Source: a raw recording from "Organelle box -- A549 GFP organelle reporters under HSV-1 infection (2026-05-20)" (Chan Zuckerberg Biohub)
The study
Live A549 human lung adenocarcinoma cells, each well carrying one of eight GFP-tagged organelle markers, are left uninfected or given mCherry-tagged herpes simplex virus 1 (HSV-1) at MOI 3 and imaged on a spinning-disk confocal every 3 h.

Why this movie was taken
It is one of 16 fields of infected well B4 with the VPS35 marker; 9 fields of well A4 are the uninfected control. Nobody chose it for what it shows, and it may be uneventful. Four panels show one field: top left, GFP-VPS35 (retromer / endosomes), maximum projection that may not span the cells' whole depth; top right, label-free phase, one plane; bottom left, the virus's mCherry, which fills infected cells, one plane; bottom right, Hoechst (DNA), one plane. Eight frames at 0, 3, 6, 9, 12, 15, 18 and 21 h after virus was added; 0.349 µm per pixel. Fluorescence is shown at fixed contrast with gamma 0.7, and the brightest parts can saturate. Bleaching, drift and focus are not corrected. Cells can move, divide or detach unseen between frames. Fields of one well may overlap and are not independent replicates.

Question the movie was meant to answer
Do the VPS35 signal, the cells' form, the viral mCherry and the nuclear DNA stain change over 21 h after virus is added, and if so when and in which cells?

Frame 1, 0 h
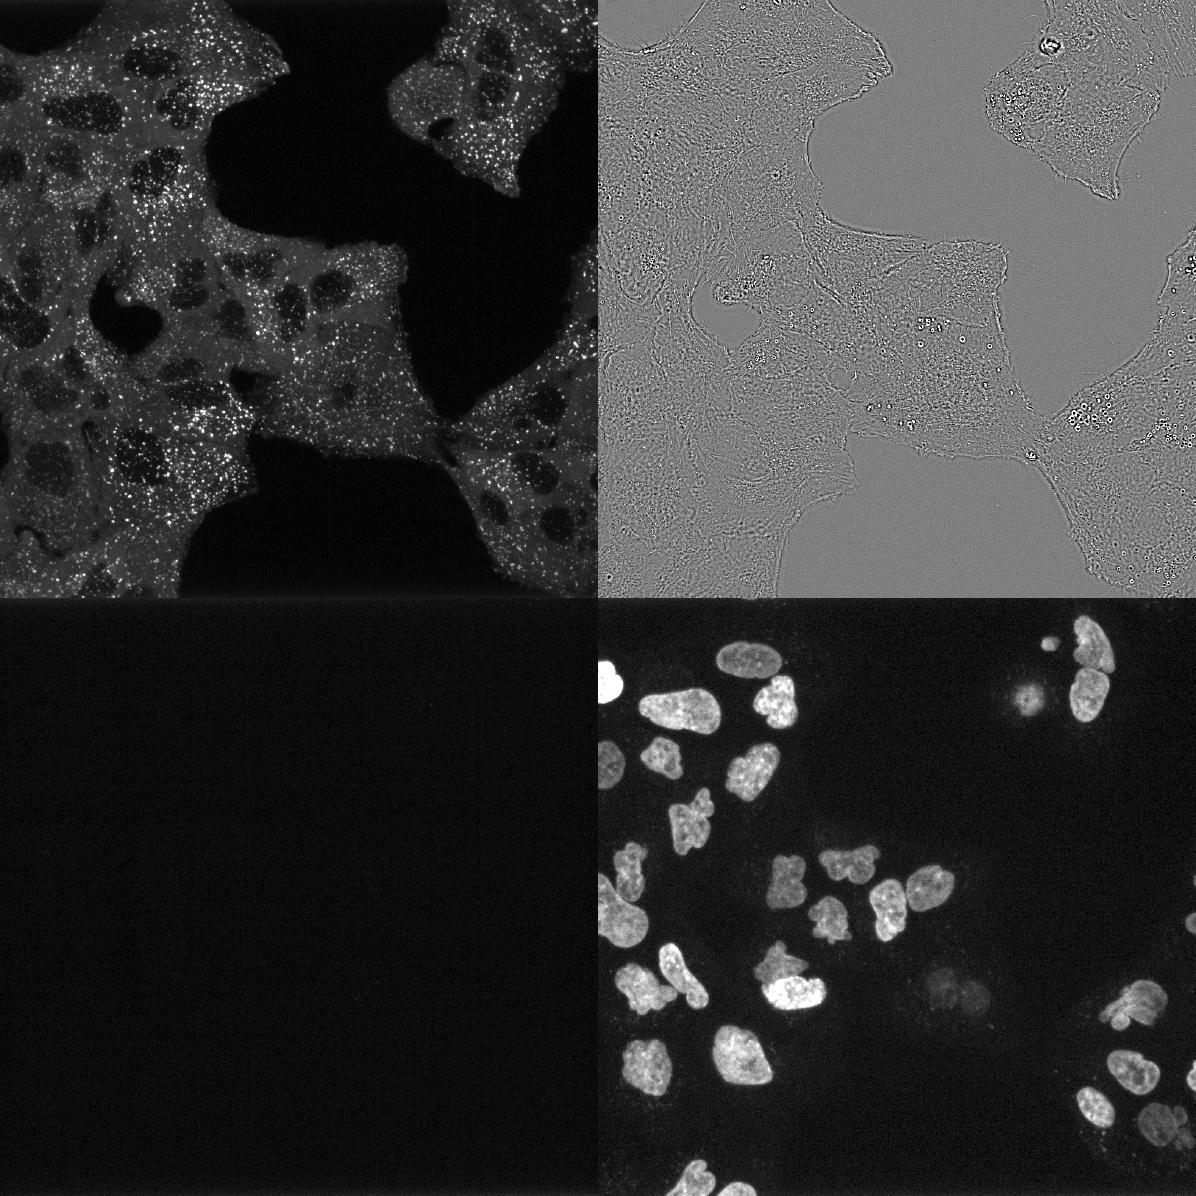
These A549 lung epithelial cells sort membrane proteins through endosomes. VPS35 is the core subunit of retromer, which cycles between the cytosol and endosomal membranes, where it helps send cargo back to the Golgi or the plasma membrane. The experiment asks whether this system changes as HSV-1 takes over the cell. From other work, the virus fuses at the surface or after endocytosis, delivers its genome to the nucleus, expresses its genes in a cascade, replicates its DNA in nuclear compartments and acquires its final envelope from trans-Golgi or endosomal membranes.

At 0 h the cells look uninfected. VPS35 sits on many separate puncta spread through the cytoplasm over a fainter, probably cytosolic pool, and is largely excluded from nuclei; puncta brightness and density vary between neighbours. The cells are flat and joined in islands with spread edges, and some hold clusters of round vesicles or droplets. Most nuclei have textured chromatin, and many are lobed even before infection could act. One cell in the upper island has a compact, ragged DNA mass and no clear VPS35-free nucleus, so it may be in mitosis. No viral mCherry is detectable, as expected before viral gene expression, though this cannot show which cells have taken up virus.

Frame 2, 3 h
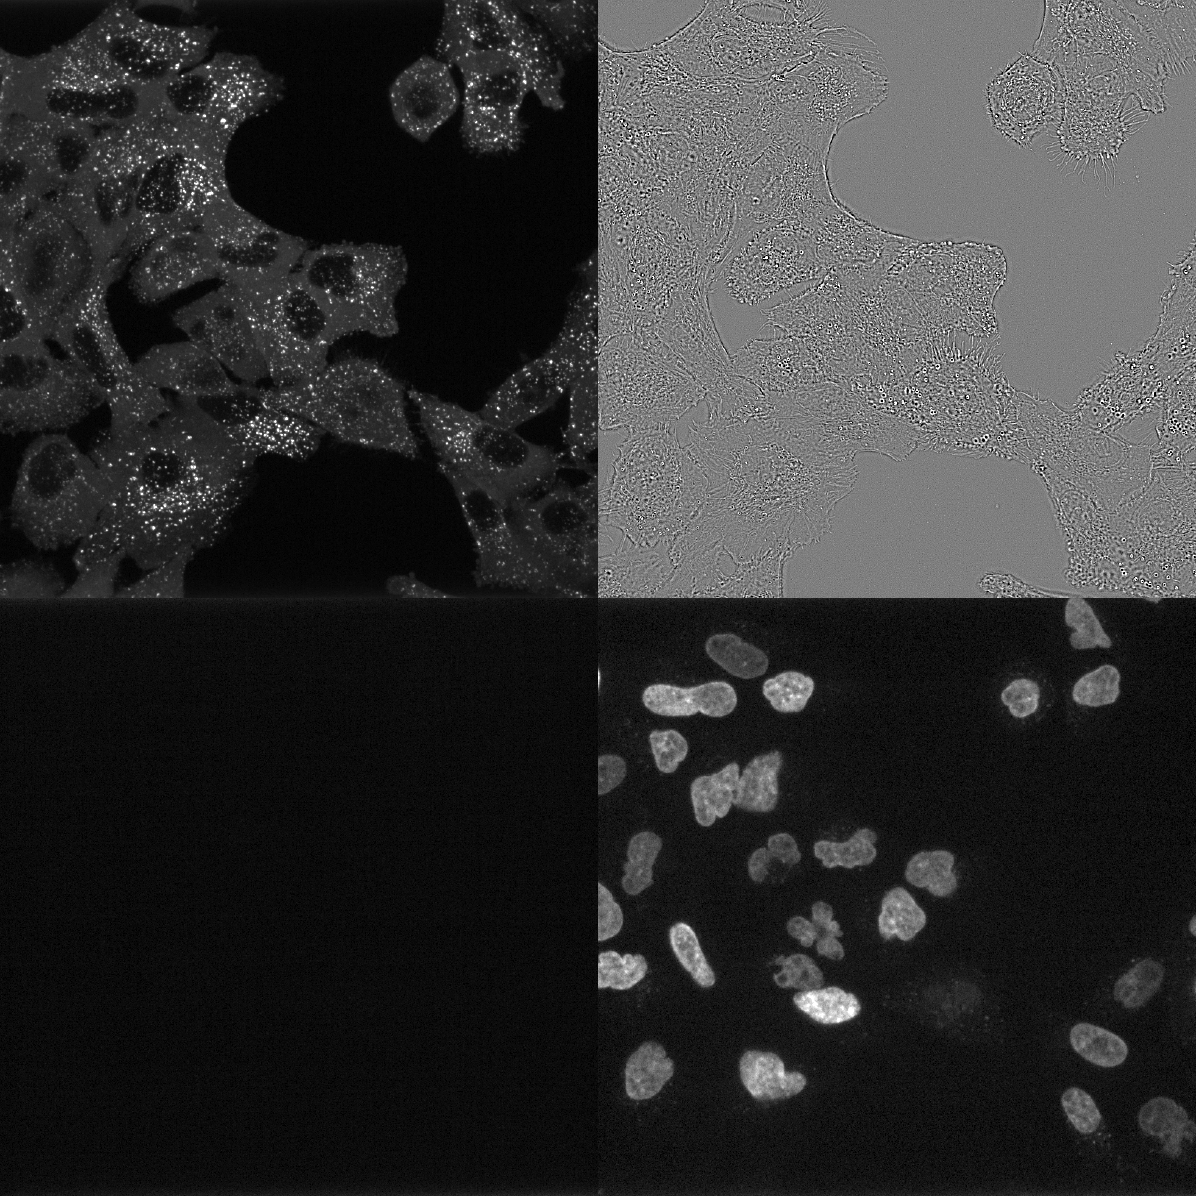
By 3 h many cells have contracted and loosened from their neighbours, while none makes detectable viral mCherry. The upper island has pulled back its lower edge, leaving fine retraction fibres still attached to the dish. Similar fibres fringe a cell in the large island, and gaps have opened between cells that were a continuous sheet. This suggests weaker adhesion or higher actomyosin tension. Uninfected fields do the opposite over the same 3 h, gaining 9-14% in cell-covered area while this field loses about 6%, so ordinary motility is an unlikely cause. Virus entry or early gene expression probably drives it, though the inoculum itself or a difference between the wells remains possible.

VPS35 remains on puncta, but in several cells these now gather beside the nucleus, leaving outer cytoplasm with mainly the diffuse pool. Endosomes may be carried inward as cells retract, so this need not mean retromer has changed.

The possible mitotic cell now has a compact interphase nucleus and stands apart from its island; no second daughter is evident, so division is unproven. Hoechst is about a third dimmer, but uninfected nuclei dim by a tenth to a third as well, so bleaching or dye loss explains it better than infection.

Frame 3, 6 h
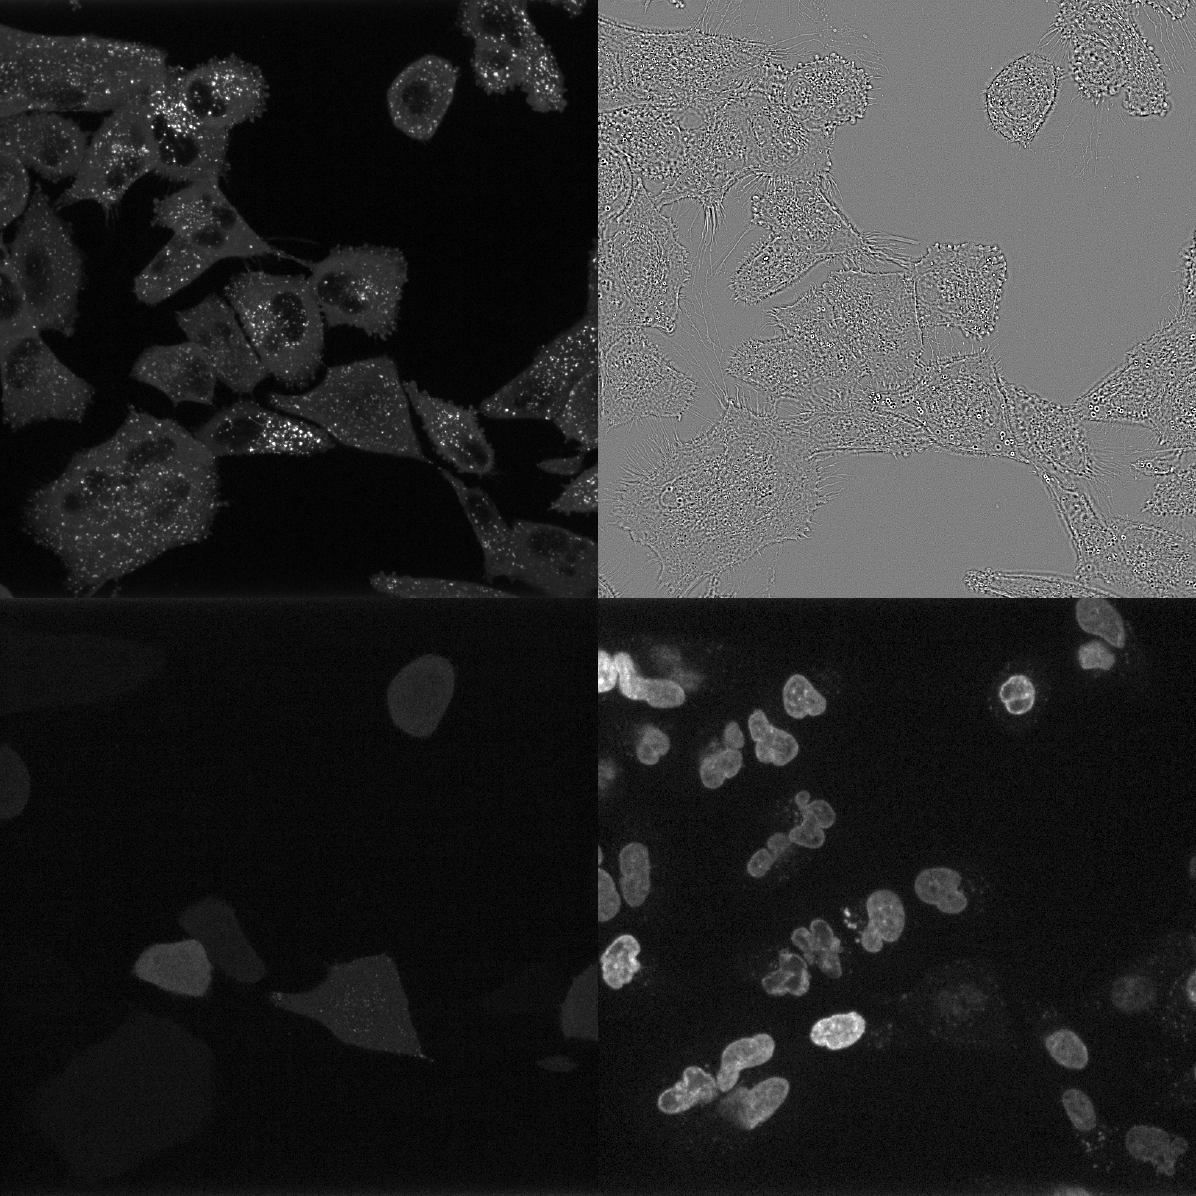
The first cells have now reached detectable viral gene expression, at uneven levels: mCherry fills the solitary upper cell, a small central cell and its neighbour, and a triangular cell, and is fainter in several others. The triangular cell already carries fine mCherry foci above its diffuse signal. Most cells remain dark, which could reflect slower infection or none.

In the solitary cell, Hoechst-stained DNA has moved to a rim and a bar across the nucleus. The small central cell also has a rimmed nucleus with dark areas. Viral replication compartments, which displace host chromatin to the nuclear edge from about 4 h in other cells (PMC6832731), probably occupy these spaces.

Retraction is at its steepest, with cell-covered area down by about a quarter since 3 h. Cells without detectable mCherry take part, so contraction does not track reporter level.

The small mCherry-positive cell has few VPS35 puncta over a diffuse pool, but the solitary cell had sparse puncta before its mCherry appeared, so retromer loss is unproven. At the lower left, one continuous outline now encloses at least three nuclei and uniform faint mCherry where separate cells lay; fusion is possible, though overlap or migration could mimic it, and A549 cells with several nuclei occur in this well at the start of the experiment.

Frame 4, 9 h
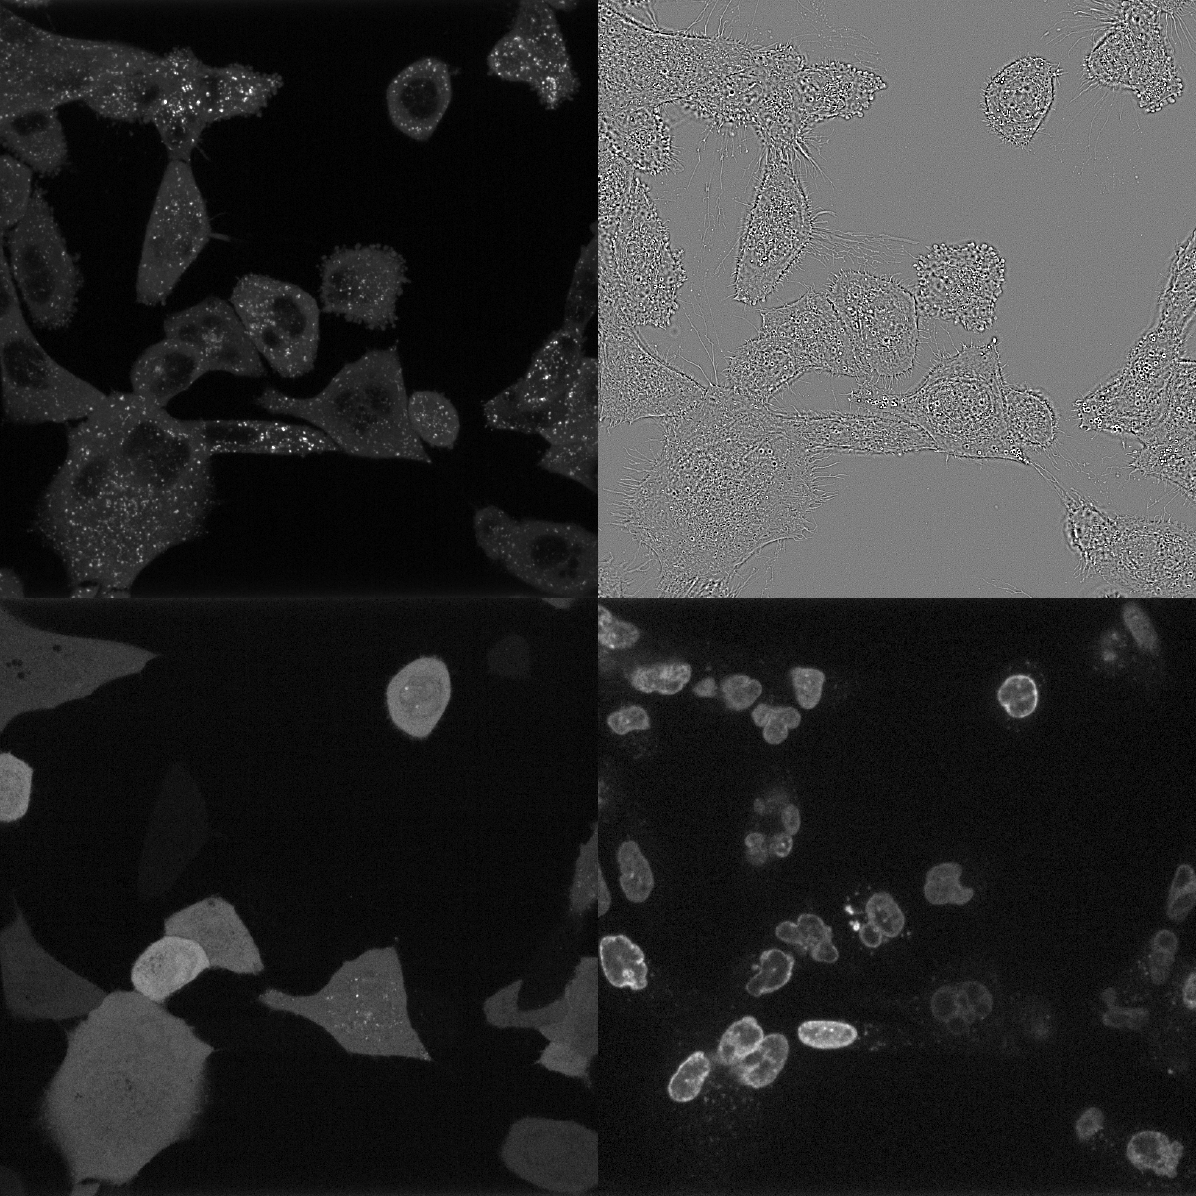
Viral gene expression has accelerated and reached more cells. mCherry is much brighter in the solitary, small central, triangular and multinucleate cells, and now obvious in cells at the left, right and lower-right edges. Its rise throughout the lower-left outline, without an internal boundary around the clustered nuclei, strengthens the case for shared cytoplasm, though not for how it arose.

Host DNA is now rimmed around dark areas in the solitary, triangular and multinucleate cells, consistent with expanding viral replication compartments. A central cell with no more than a trace of mCherry also has a rimmed, lobed nucleus, so reporter may lag infection or the shape may be unrelated.

VPS35 puncta are sparse in the triangular and small central cells but abundant in the multinucleate one, so retromer has not uniformly left endosomes. Judged against the diffuse pool, which allows for overall dimming, puncta density across the field has fallen by about a third since 0 h, whereas uninfected cells keep theirs. Bleaching alone therefore does not explain the thinning, although cell rounding, which thickens the diffuse layer, could contribute.

Cells without mCherry still change shape: the spindle cell beside the triangular one has rounded, and the square cell has become more isolated, its margin beaded with small blebs.

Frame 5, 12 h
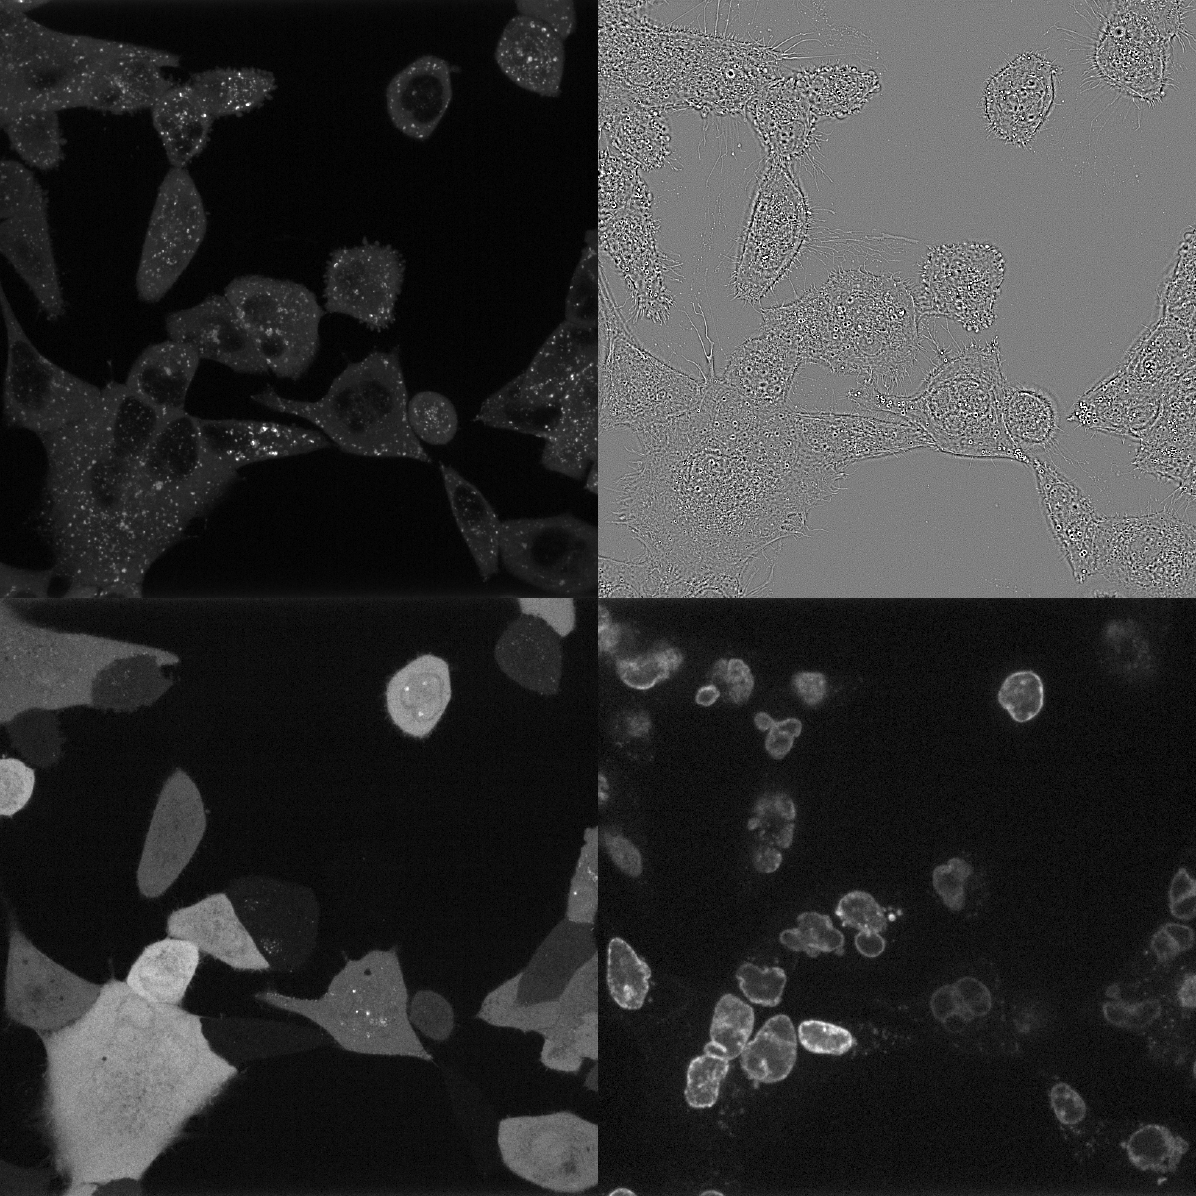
Viral gene expression is now spreading through most of the field, with cells starting at different times. mCherry climbs steeply in the multinucleate cell and in the spindle cell below what remains of the large island, which was barely positive at 9 h. It rises from a trace in the rounded cell beside the triangular one, and becomes faint but clear in two more: the central cell whose nucleus was already rimmed, supporting the idea that reporter can lag nuclear change, and the elongated cell between the multinucleate and triangular ones. The elongated cell's DNA is beginning to gather at its nuclear edge, so it is probably infected too. Slow primary infection or spread from neighbours could explain these late starters.

Sharp mCherry steps persist between several touching cells, including the central pair, so these have not freely mixed cytoplasm. Bright mCherry foci have strengthened in the solitary cell's nucleus and in the triangular cell, perhaps protein assemblies.

The multinucleate cell's nuclei look larger, with paler interiors, probably from expanding replication compartments. It still carries many VPS35 puncta, so strong viral expression has not stripped retromer from endosomes. The square cell stays contracted, blebbed and mCherry-dark.

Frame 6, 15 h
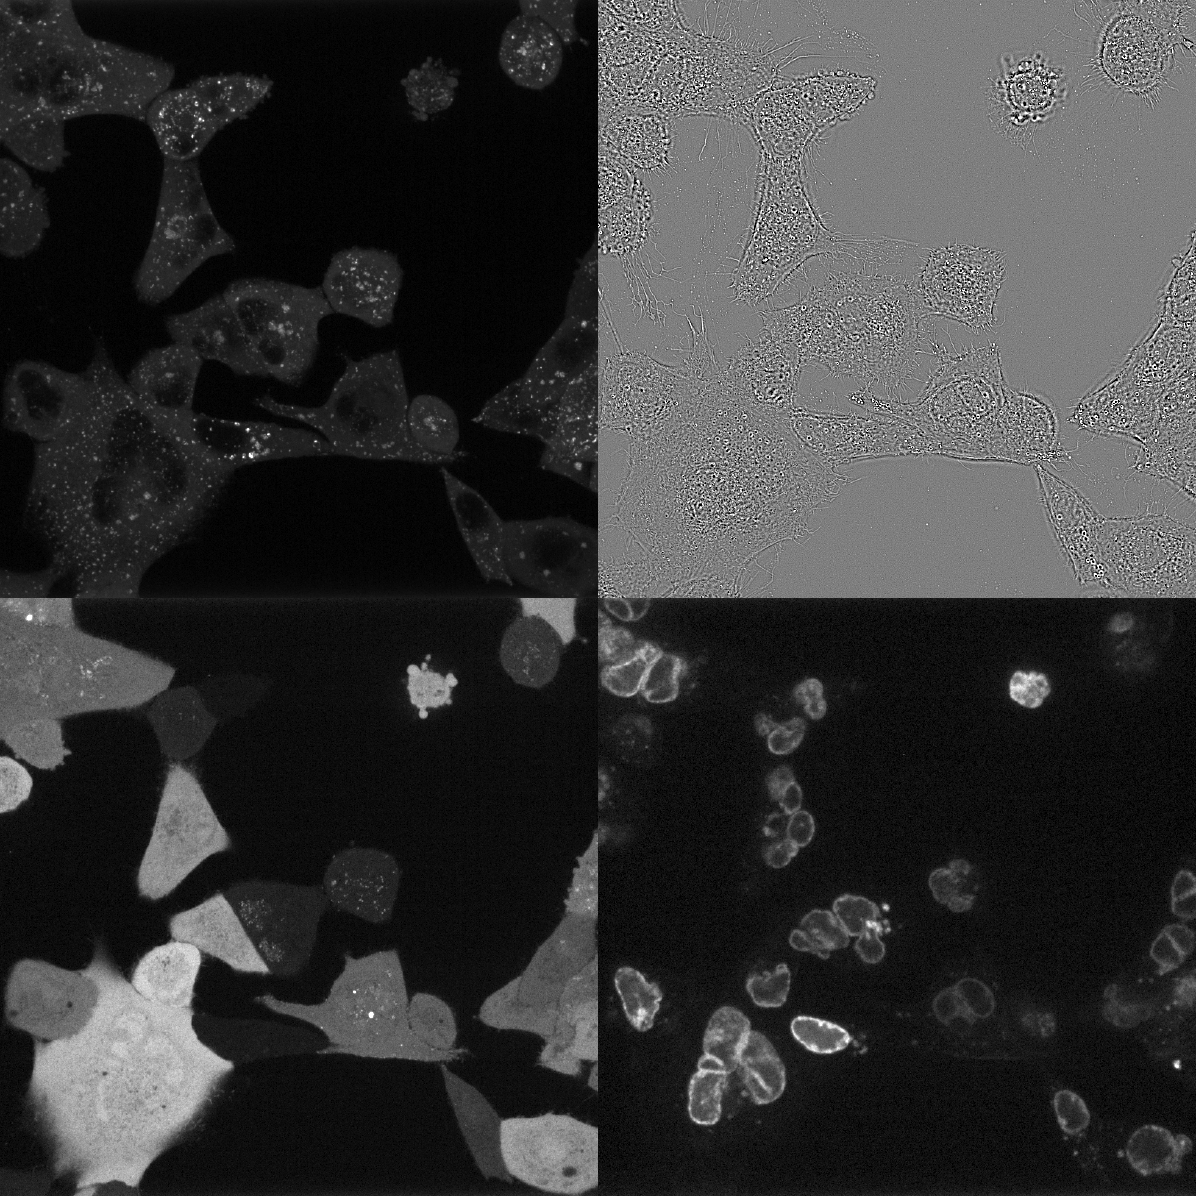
The solitary cell, among the earliest and brightest expressers, has died or is dying: it has shrunk and blebbed, its rimmed nucleus has collapsed into compact, bright DNA, and only sparse VPS35 puncta remain. It still holds mCherry, so its membrane has probably not fully ruptured. This looks apoptosis-like, but shape cannot prove the pathway.

Infection keeps advancing elsewhere. The spindle cell has brightened, become triangular and formed rimmed nuclear lobes, and nuclei in the large island's remnant now show enlarged dark interiors, probably replication compartments. In the elongated cell DNA now forms a strong rim, about twice as bright as the nuclear interior, although its mCherry stays very low.

The square cell becomes faintly mCherry-positive as its blebbed margin settles into fine protrusions, so blebbing here is reversible and not by itself a sign of death. Its VPS35 puncta are more numerous than at 12 h, while the faint central cell's are fewer and gathered into brighter clusters. mCherry foci appear or multiply in both, but rarely coincide with VPS35 puncta, which argues against retromer-bearing endosomes; autofluorescent lysosomes or viral protein assemblies remain possible. Signal bleed-through is unlikely, because the elongated cell's VPS35 puncta are brighter yet its mCherry foci are barely detectable. The multinucleate cell keeps many small, dispersed puncta, so endosome responses differ between cells.

